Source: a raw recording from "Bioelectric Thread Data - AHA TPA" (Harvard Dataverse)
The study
The authors make "bioelectric threads", Matrigel-coated fibrin threads seeded with human iPSC-derived cardiomyocytes (WTC-GCaMP6f line) plus 5% human cardiac fibroblasts in the study's protocol. The threads are meant to carry excitation between pieces of heart tissue. Fabrication conditions such as cell density and cell purity are varied.

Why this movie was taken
It is one of several culture recordings of threads at different days after seeding, with purified or unpurified cardiomyocytes and different seeding densities. Here the cells are purified and the thread is at day 7. It is a single brightfield view converted to grey, so the calcium sensor is not being read. No stimulation is recorded, and use of a contraction blocker is not stated. It was filmed through a microscope with a consumer camera at 29.97 frames/s: 153 frames, 33.4 ms apart, 0-5.07 s, the whole recording. The image is shrunk from 1920x1080, with one fixed contrast and gamma 0.7. Scale is unknown and magnification differs between movies. Shifts of the whole field may be stage or camera shake.

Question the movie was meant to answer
What does a thread seeded with purified cardiomyocytes look like at day 7, and does the thread or any cell on it move during the recording?

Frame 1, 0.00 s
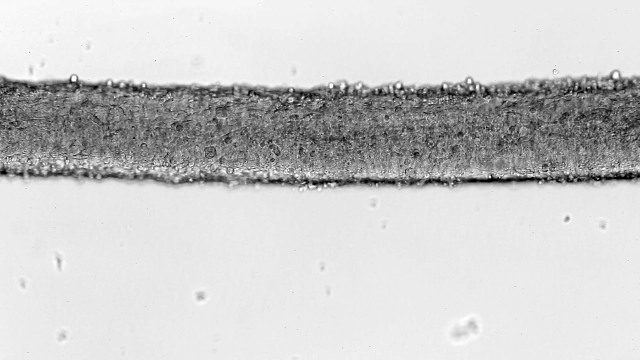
The bioelectric thread is a fibrin strand coated with Matrigel, whose laminin and collagen IV give human iPSC-derived cardiomyocytes a surface to grip through integrins. The protocol adds about 5% cardiac fibroblasts, which in other engineered heart tissues lay down and remodel matrix. Once neighbouring cardiomyocytes join through gap junctions, an action potential in one can excite the next; calcium entry then triggers release from the sarcoplasmic reticulum, and sarcomeres shorten. A connected thread could therefore carry excitation lengthwise, and beating would show as rhythmic displacement of its edges or texture. Unlabelled brightfield reveals that mechanical output but neither voltage nor calcium, so stillness would not prove electrical silence.

At day 7 the thread is intact and holds cells along its whole visible length. Its core is grainy, with scattered round outlines that are probably cells on or near the surface, and short streaks along the axis that could be spread cells or fibrin bundles. Both margins carry small, bright, refractile beads, probably rounded cells that are weakly attached or dying, although some could be blebs or debris. No clearly continuous sheet of elongated muscle can be made out, so coupling remains unknown. One frame cannot show whether anything contracts.

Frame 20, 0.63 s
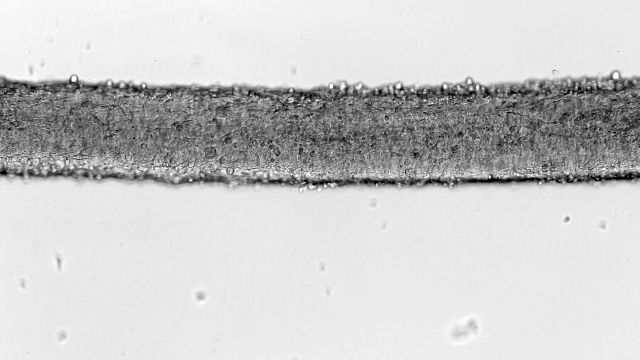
The thread shows no visible contraction in this first 0.63 s: its margins, the rounded cells along them and the round outlines in its core all hold their positions, with no local shortening or twitch that returns.

That is weak evidence against beating. In other cultures, spontaneous iPSC-cardiomyocyte rhythms often run near one beat per second or slower, so this interval could fall entirely between contractions, with cytosolic calcium low and cross-bridges mostly detached. If cells did fire here, their shortening was too small to see. Immature cardiomyocytes with sparse, poorly aligned sarcomeres would pull weakly, and a thick fibrin core, perhaps held at its ends, could absorb that force with almost no displacement. Cells that are quiescent or blocked from contracting would look the same. A longer stretch without motion would make a simple pause between beats less likely.

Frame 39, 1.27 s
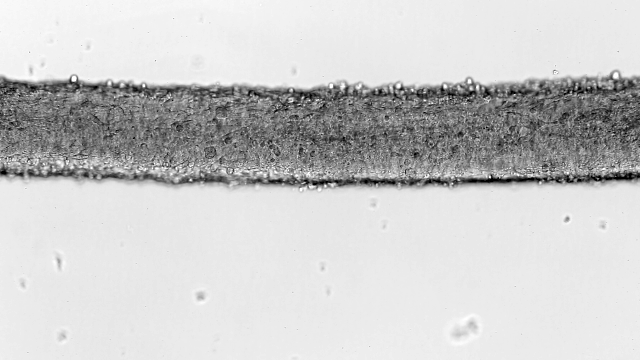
The thread stays mechanically quiet: from 0.63 to 1.27 s neither margin shifts, the rounded cells along the edges keep their spacing, and the outlines and streaks in the core neither converge nor separate. Local shortening should draw neighbouring landmarks together and then release them, even if the thread's ends were held, and none do so visibly.

With 1.27 s now covered, a regular visible beat faster than about 0.8 per second should have shown at least part of a contraction, since iPSC-cardiomyocyte twitches in other preparations typically last several hundred milliseconds. A pause between beats therefore now requires a slower or irregular rhythm. Otherwise the cells are probably resting, blocked, or shortening too weakly to strain the fibrin. The stillness cannot separate these, and it says nothing about whether purification left enough connected cardiomyocytes to conduct.

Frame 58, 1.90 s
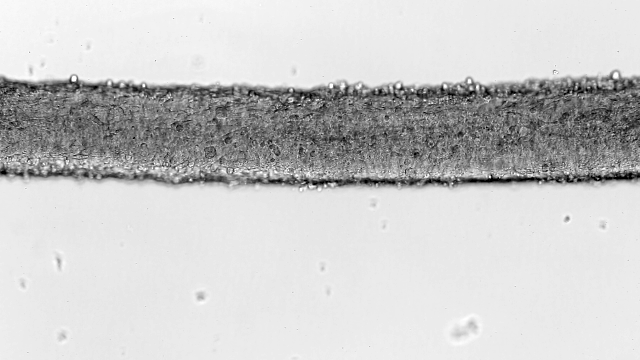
The thread remains mechanically at rest through 1.90 s. Its margins, the rounded cells along them and the outlines in its core keep the same positions, and no single cell or short segment twitches against its neighbours. A regular rhythm with visible shortening would now have to be slower than about one beat every 1.9 s, or roughly 30 per minute. That is still possible for iPSC-derived cardiomyocytes, but a simple pause is less likely than before.

The absence of local twitching also matters. Poorly coupled cardiomyocytes that fire independently would be expected to tug at separate spots and times, and no such patchwork appears. Uncoordinated beating strong enough to deform the surface is therefore unlikely in this stretch. Electrically quiet cells, contraction block, or shortening too weak to strain the fibrin all remain open.

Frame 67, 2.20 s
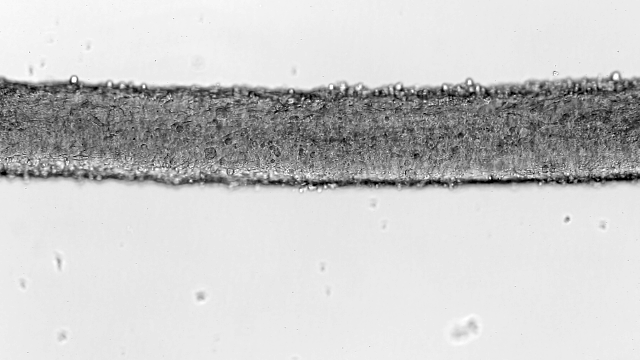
The thread leaves rest in this interval. It is still until about 2.1 s, then the whole visible stretch shifts sideways within roughly 100 ms, by about 1% of its width at 2.20 s. Rounded cells on both margins and the outlines in the core travel together, while the loose particles settled beside the thread stay put, so this is not camera shake.

The stretch moves as one piece: the margins do not approach each other, and the core outlines keep their spacing, so no segment here has measurably shortened. A fast start of this kind could be a twitch beginning beyond the view, where calcium release engages cross-bridges and the pull travels through the fibrin. A push from moving medium would also carry the thread bodily, and particles resting on the dish would not necessarily show it. In a twitch the pull should peak within a few hundred milliseconds and then release. The direction and timing of what follows are therefore the real test; one displaced position does not make a beat.

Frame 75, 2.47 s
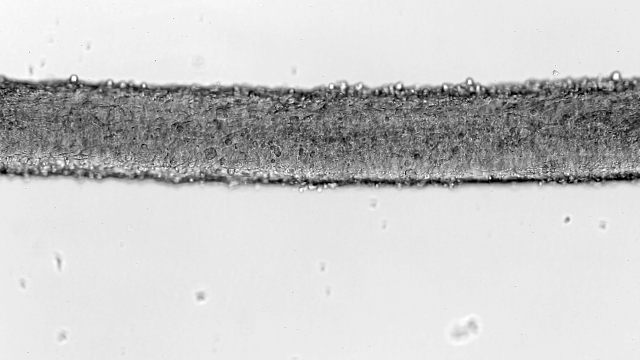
The thread reaches the peak of its sideways shift and reverses. Between 2.27 and 2.34 s it stands about 1 to 2% of its width from rest, then starts back. One end of the visible stretch reverses first, by a few hundredths of a second, and by 2.47 s is back at its starting position, while the other end is still about 1% away. Rounded cells on both margins move together, and nearby loose particles stay put.

A rise lasting about 150 to 250 ms fits a cardiomyocyte contraction; single iPSC-derived cardiomyocytes elsewhere took 164 to 451 ms to contract (PMC3984432). Calcium would then be pumped back into the sarcoplasmic reticulum and the stretched fibrin would recoil. The margins do not approach each other and core outlines keep their spacing, so this is bending and sway, not local shortening. Unequal timing at the two ends suggests the load does not act evenly along the thread. Contraction outside the view could do that, and so could moving medium.

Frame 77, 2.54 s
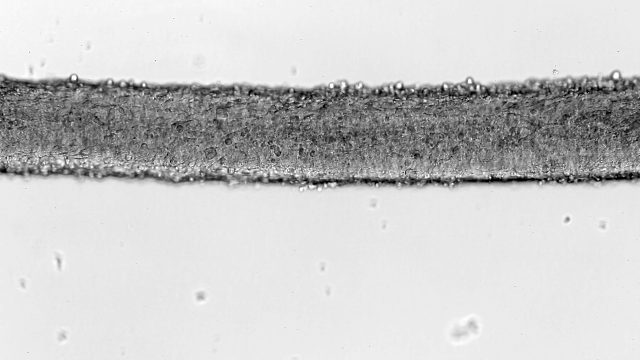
The thread does not stop where it started. Between 2.47 and 2.54 s the leading end passes its resting position and begins to bend the opposite way, while the far end is still coming back. The entire visible stretch moves by roughly half a percent of its width, rounded cells on both margins and core texture together, and the loose particles beside it stay put. The ends are out of step, so the thread also tilts slightly.

Simple relaxation of a weak twitch, with calcium falling, cross-bridges detaching and fibrin recoiling, should bring the thread to rest without crossing over. The crossing therefore needs either springy overshoot or a second load pulling the other way. One possibility is that cardiomyocytes in different parts of the thread, probably beyond the view, shorten one after another; a change in the direction of medium flow would also do it. The core outlines keep their spacing and the width does not change measurably, so no cell here is seen shortening.

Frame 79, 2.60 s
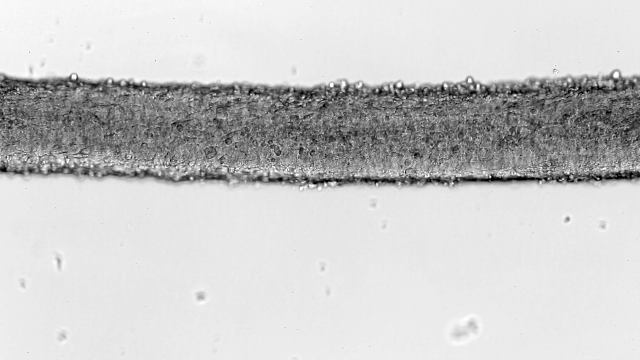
The thread keeps swinging in the new direction. Between 2.54 and 2.60 s all of the visible stretch moves by about half a percent of its width; the leading end now lies about 1% beyond rest, and the far end has only just returned to its starting position. Rounded cells on both margins travel together, the loose particles beside them stay fixed, and there is no measurable change in width or in the spacing of core outlines.

The motion has become a steady outward swing. A soft, damped fibrin thread recoiling from a small displacement should slow as it nears rest, so passive elastic overshoot is an unlikely explanation for a swing that keeps its pace. A load is more probably being applied now. Cardiomyocytes pulling from beyond the view could supply it, with slow calcium release and compliant fibrin stretching out the rise; sustained flow of medium is the main alternative. No cell in view shortens.

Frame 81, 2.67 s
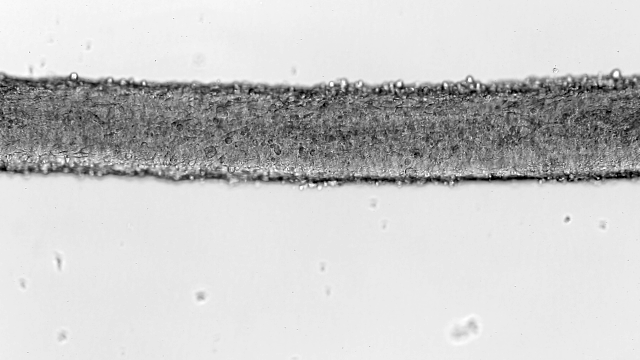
The thread is being carried further past rest. Between 2.60 and 2.67 s the whole visible stretch moves again in the same direction by roughly half a percent of its width. The leading end is now about 2% of a thread width beyond its starting position and the other end has just crossed over. Rounded cells on both margins and core texture shift together while nearby loose particles stay fixed.

The cells do not slide apart or together along the axis, and neither the width nor the spacing of the core outlines changes measurably, so the thread bends without visible shortening. The swing is now larger than the first small shift and opposite to it. If cardiomyocytes cause it, the pull is still growing some 300 ms after the reversal, slower than many single-cell twitches but possible when force passes through a long, viscoelastic fibrin strand. A slow push from the medium would look the same, so the pace alone does not identify the cause.

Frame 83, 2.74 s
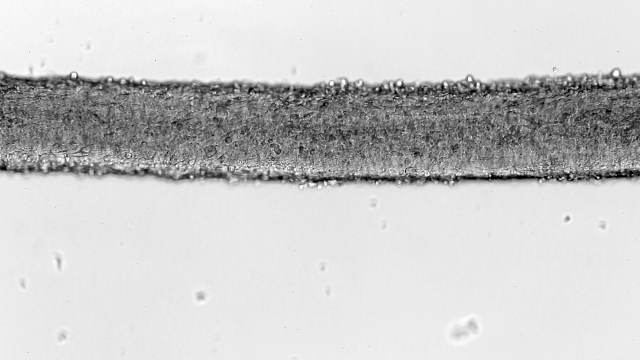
The thread is still swinging outward, with no sign of stopping. Between 2.67 and 2.74 s all of the visible stretch moves about another half percent of its width, so the leading end lies nearly 3% and the far end over 1% beyond rest. Rounded cells on both margins and the core outlines between them go together, nearby loose particles stay fixed, and no cell twitches on its own.

The pace has hardly changed since about 2.5 s, which means the load is being sustained. In cardiomyocytes that would require calcium to stay high enough to keep cross-bridges cycling, as in the long action potentials of some immature cells, or several groups of cells firing in turn. A thread merely recovering from a small disturbance would be slowing by now, so recoil is unlikely. Steady flow of the medium against a loosely held thread remains possible. The fixed spacing of the core outlines again places any shortening outside this view.

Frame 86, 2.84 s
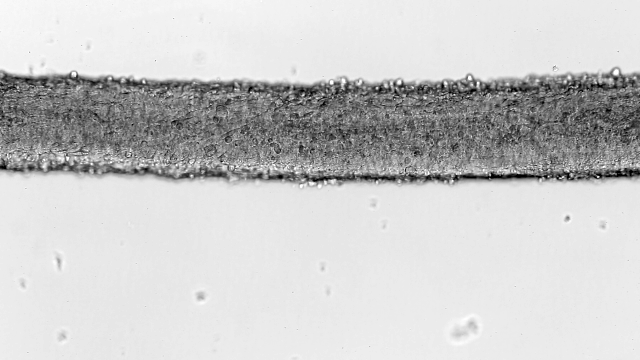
The thread bends further from rest at a steady pace. Between 2.74 and 2.84 s the rounded cells on both margins, and the round outlines between them, move by a little under 1% of the thread's width. The leading end is now about 3.5% and the far end over 2% beyond the starting position. Nearby loose particles stay fixed. Width and core spacing do not change measurably, and no cell twitches on its own.

Some fine outlines in the core lose sharpness as the thread moves, so it probably also rolls slightly or shifts in depth; fading outlines should not be read as cells changing shape. The swing has lasted about half a second, longer than the contraction phase of a typical single iPSC-cardiomyocyte. Prolonged calcium elevation in immature cells, contraction spreading along a part of the thread outside the view, or lag in viscoelastic fibrin could lengthen it. Moving medium is the other candidate.

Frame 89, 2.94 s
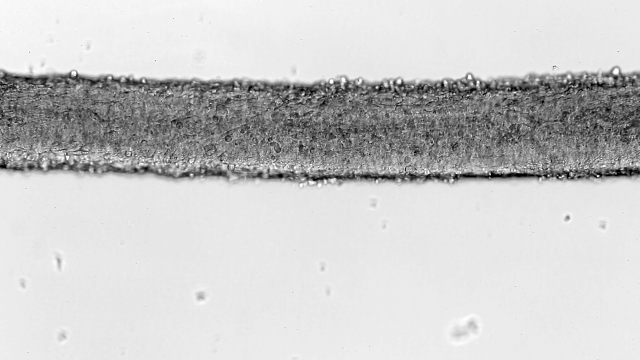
The thread continues its outward swing. Between 2.84 and 2.94 s rounded cells on both margins move together by another 0.7 to 0.9% of the thread's width, leaving the leading end a little over 4% and the far end about 3% beyond rest. Loose particles beside them stay fixed. The width and the spacing of outlines in the core do not change measurably, and no cell twitches against its neighbours.

The far end is now moving slightly faster than the leading end, so the tilt between them is starting to shrink and the stretch is moving more as one piece. That suits a thread drawn sideways by tension acting along it, as when cells elsewhere shorten and take up slack, but broad flow would also carry it evenly. Because the movement lasts so long, one fast, synchronous twitch is not a sufficient description: either force is sustained, or it reaches this stretch through slow fibrin. No local shortening is visible to decide between muscle and medium.

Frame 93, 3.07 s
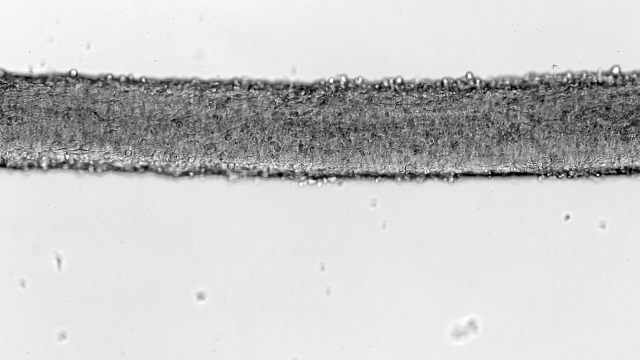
The thread is still being displaced, but more slowly. Between 2.94 and 3.07 s the rounded cells on both margins move a further 1% or so of the thread's width, so the leading end is about 5% and the far end about 4% beyond rest. The leading end is slowing first. The loose particles stay where they were, the core outlines hold their spacing along the axis, and no cell twitches on its own.

Slowing would be expected as cross-bridge force levels off and the stretched fibrin resists further bending; a thread pushed by medium would slow in the same way as its elastic resistance balanced the drag. The balance point matters because it comes before any release. If a contraction holds the thread here, falling calcium should let the fibrin pull it back fairly promptly and without outside help, and that recoil should be fast at first and then fade.

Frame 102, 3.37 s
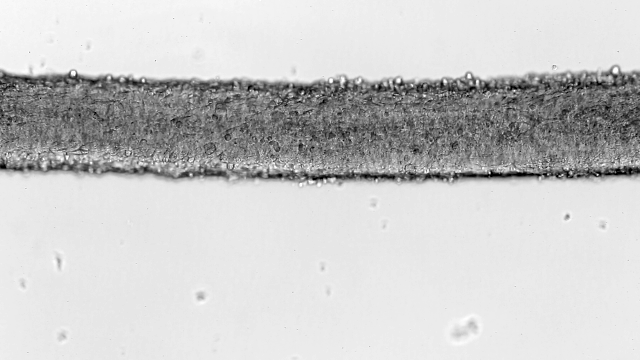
The thread reaches its greatest displacement and starts back. It slows to a brief turning point at about 3.2 to 3.3 s, with the leading end about 6% and the far end about 5% of a thread width beyond rest, and by 3.37 s both have returned by about 1%. Rounded cells on both margins move together beside the fixed loose particles, and core outlines keep their axial spacing.

The load has been released quickly. In cardiomyocytes, SERCA and the sodium-calcium exchanger would lower calcium, cross-bridges would detach, and the stretched fibrin would draw the thread back. The whole sequence so far is a small shift one way, about 0.2 s long, then a larger swing the other way lasting nearly a second. That is not the simple rise and fall of one synchronous twitch in view. Contraction passing through different parts of the thread outside the field could produce both phases; a pulse of medium flow that reversed could too. No cell here shortens.

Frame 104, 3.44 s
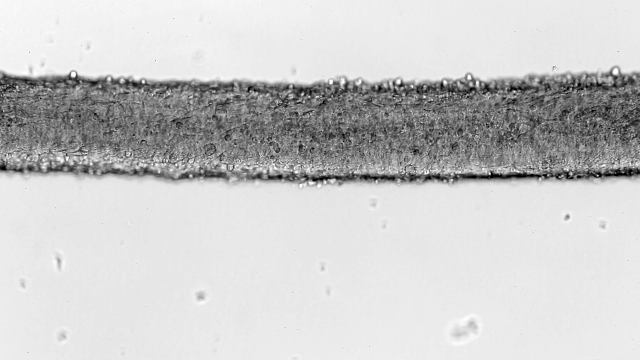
The thread is recoiling toward rest. Between 3.37 and 3.44 s the rounded cells on both margins, with the core outlines between them, move back by about 1% of the thread's width, while the loose particles beside them stay fixed. Both ends of the visible stretch now move almost equally, and the width and axial spacing of cells do not change measurably.

The return is nearly twice as fast as the outward swing, roughly 16% of a thread width per second against about 9%. A quick return fits loss of a sustained pull: once cross-bridges detach, energy stored in bent or stretched fibrin is freed at once, and only drag from the medium and within the hydrated fibrin holds it back. The uniform motion also suits elastic recoil of a whole strand better than local shortening in view. It does not tell whether muscle or moving medium supplied the load, since a flow that stopped abruptly would release the thread in the same way.

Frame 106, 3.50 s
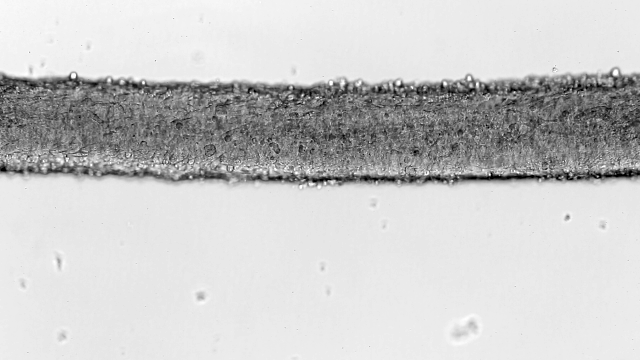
The thread continues to recoil and has covered about half of its way back. From 3.44 to 3.50 s the rounded cells on both margins, with the core texture between them, move about another 1% of the thread's width toward rest, while nearby loose particles stay fixed. Between 2 and 3% remains. The two ends are now almost equally displaced, so the tilt of the main swing has largely gone. The width and the spacing of surface cells do not change measurably.

Half-recovery about 0.25 s after the turning point is compatible with cardiomyocyte relaxation; single iPSC-derived cardiomyocytes elsewhere took about 0.2 to 0.6 s to relax (PMC3984432). It is equally what a soft strand would do on its own once a load is removed, because fibrin is elastic and the medium damps it. The fine outlines in the core are sharpening again, as expected if the thread is also rolling or settling back in depth. No cell here visibly shortens or lengthens.

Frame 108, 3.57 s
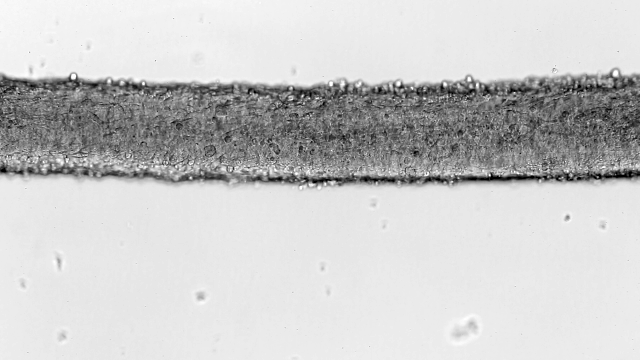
The thread is still returning toward rest, now more slowly. From 3.50 to 3.57 s the rounded cells on both margins, with the core outlines between them, move back by a little over half a percent of the thread's width, leaving about 1.5% to go. Nearby loose particles stay put, and there is no measurable change in width or in cell spacing along the axis.

The slowing fits elastic recoil: the restoring force in the fibrin falls as the thread straightens, while drag from the medium and from water moving through the gel persists. If a contraction supplied the load, most cross-bridges have probably detached by now and calcium is low again. There is no new pull in either direction and no cell twitches on its own. The thread has therefore made one two-way movement, a small shift and a larger opposite swing, and is now recovering from it. A single such movement cannot show a rhythm.

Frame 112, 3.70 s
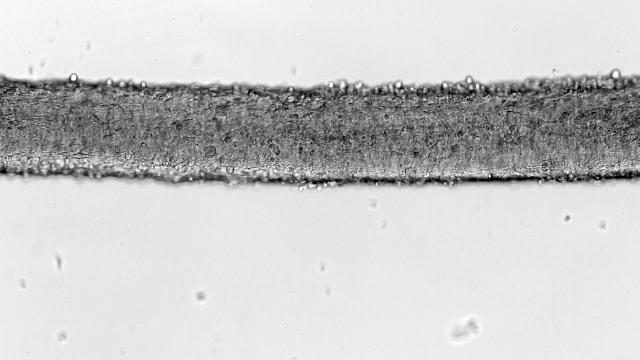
The thread is settling back, and most of its displacement has gone. From 3.57 to 3.70 s, rounded cells on both margins, with the streaks and outlines between them, move together toward rest until less than 1% of the thread's width remains. The loose particles beside them stay fixed. Width and cell spacing do not change measurably, and no cell twitches on its own.

The remaining distance shrinks in proportion to itself, with a time constant near 0.2 s over this stretch, and there is no overshoot. That is the signature of an overdamped elastic strand: fibrin pulls the thread back while the medium and the hydrated gel resist. It argues against the earlier crossing of the rest position having been a free, springy rebound, since the same thread does not rebound now. Something must have loaded the thread in the opposite direction then. Cardiomyocytes contracting beyond the view are one candidate, a reversing flow of medium the other.

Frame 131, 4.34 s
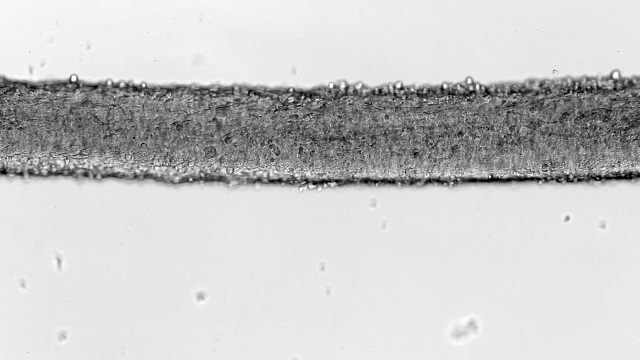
The thread finishes its recovery. From 3.70 to 4.34 s, rounded cells on both margins, with the branching outlines between them, creep the last fraction of a percent of the thread's width toward their starting position, while loose particles beside them stay fixed. About nine-tenths of the return is over by 4.0 s, and only a slow trace follows. The core outlines are as sharp as at the start, the width and cell spacing do not change measurably, and no cell twitches on its own.

The final creep is slower than the main recoil, with a time constant nearer 0.35 s. Hydrated fibrin behaves like this in other work, with a quick elastic return and then a viscous tail, and a last trace of falling cross-bridge force would be hard to tell from it. The whole movement, from about 2.1 to 4.0 s, lasted about 2 s, long beside a single-cell twitch. The cells in view stay relaxed or silent throughout this stretch.

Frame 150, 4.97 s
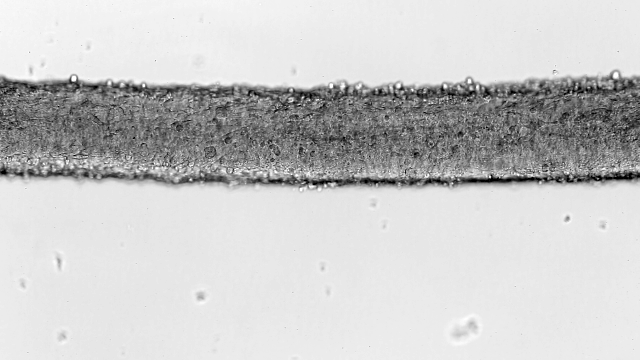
The thread is at rest again: from 4.34 to 4.97 s the rounded cells on both margins keep their distances from the fixed loose particles to within about 0.1 to 0.2% of the thread's width. Core outlines hold their spacing, and no cell twitches. The resting position matches that at the start of the recording.

Return to the same place shows that the fibrin was deformed elastically and that no lasting shortening or slip remains. The thread made one two-way movement, a small shift at 2.1 s, a larger opposite swing that peaked at about 3.2 to 3.3 s, and a damped recovery. A single event gives no interval, so a rhythm can be neither shown nor excluded; a beat every few seconds would fit. The two phases are unlike one synchronous twitch in view, yet passive rebound cannot explain the reversal in so damped a thread. Contraction beyond the view and a reversing flow of medium both remain possible, and the thread's electrical activity stays unknown.

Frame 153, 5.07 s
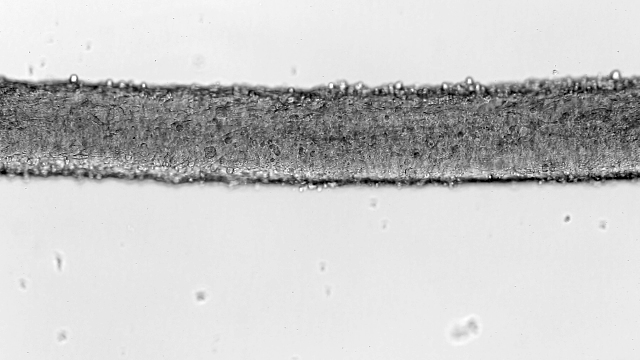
The thread stays at rest through the end of the recording. From 4.97 to 5.07 s the rounded cells on both margins keep their distances from the fixed loose particles, core outlines hold their spacing, and no cell twitches. A tenth of a second adds little, but no new pull has begun.

About a second has now passed since the recovery was essentially complete, and about 3 s since the movement began. Any regular rhythm must therefore be slower than about one beat every 3 s. Slow, discontinuous firing is known in young engineered tissue: cardiomyocytes in fibrin-based human heart tissue fired at 0.08 to 0.7 per second in other work (PMC3197640). Over these 5 s no cell in view visibly shortens and the thread moves only as a whole. Quiescent, blocked or weakly contracting cells in this stretch all remain open, with the load on the thread coming either from contraction elsewhere along it or from moving medium.

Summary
The thread is a fibrin strand whose Matrigel coat gives human iPSC-derived cardiomyocytes an anchorage. In a coupled, beating thread, calcium-driven sarcomere shortening should pull on the fibrin, and elastic recoil should restore it. At day 7 the thread is intact and bears rounded cells along both margins.

The thread rests until about 2.1 s and then makes one two-way movement as a whole. It first shifts sideways by 1 to 2% of its width, peaking at about 2.3 s. It reverses, crosses its resting position between about 2.45 and 2.65 s, one end ahead of the other, and swings the opposite way to about 5 to 6% of its width at 3.2 to 3.3 s. It then recoils nearly twice as fast as it went out, is half back by 3.5 s and nine-tenths back by 4.0 s, and regains its starting position by 5 s without overshoot. Both margins move together. Length within the view changes by no more than about 0.02%, so no local shortening is measurable. Some core outlines lose sharpness during the swing, so the thread probably also rolls or shifts in depth.

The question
Largely answered. The 0 s frame shows appearance: a continuous thread of nearly even width, a grainy core with round outlines and axial streaks, and rounded cells on both margins. Brightfield cannot identify which are cardiomyocytes.

The thread does move: compare 0, 2.30, 2.84, 3.24, 3.50 and 5.07 s. The settled particles stay put, which excludes camera or stage shake, though not flow of the medium. No cell moves on its own. One event in 5.07 s cannot establish a rhythm, and its cause is not seen. The other purified threads of this set help: at day 5 the same kind of two-way swing occurs twice, 7.5 s apart and almost identical in shape, and at day 3 it occurs once in 6.5 s. A repeated, stereotyped swing is hard to get from chance flow, so a slow beat, with shortening beyond the view, is now the more probable reading. A regular external disturbance is not excluded. The day-7 high-density thread, by contrast, moves vigorously every 1.0 s. Electrical activity remains unknown.

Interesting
1. The movement has two opposite phases, and one end of the view reverses slightly before the other. Contraction passing through different parts of the thread outside the view could pull it first one way and then the other; this is a guess. The stretch in view does not shorten measurably, whereas cells on fibrin microthreads elsewhere beat 0.84 times per second at day 7 with about 3.6% mean strain (PMC6004416). Longer recordings along the whole thread with GCaMP6f imaging, pacing and a contraction blocker such as blebbistatin would test this; a cell-free thread would control for flow and vibration.

2. One small particle just off a margin follows the thread through both phases and back, at a nearly constant distance, while other particles stay put. That it moves with the thread is fairly certain. It may be tethered by matrix or a fine cell process, or sit on a part of the thread out of focus. Fibrin, laminin and actin staining would help.

3. Many marginal cells are round at day 7. They could be poorly attached, dying, or simply standing out in profile; their roundness is clear, their state is not. Viability dyes, troponin T and vimentin staining, and a comparison with unpurified threads at the same day could show whether purification affects attachment.

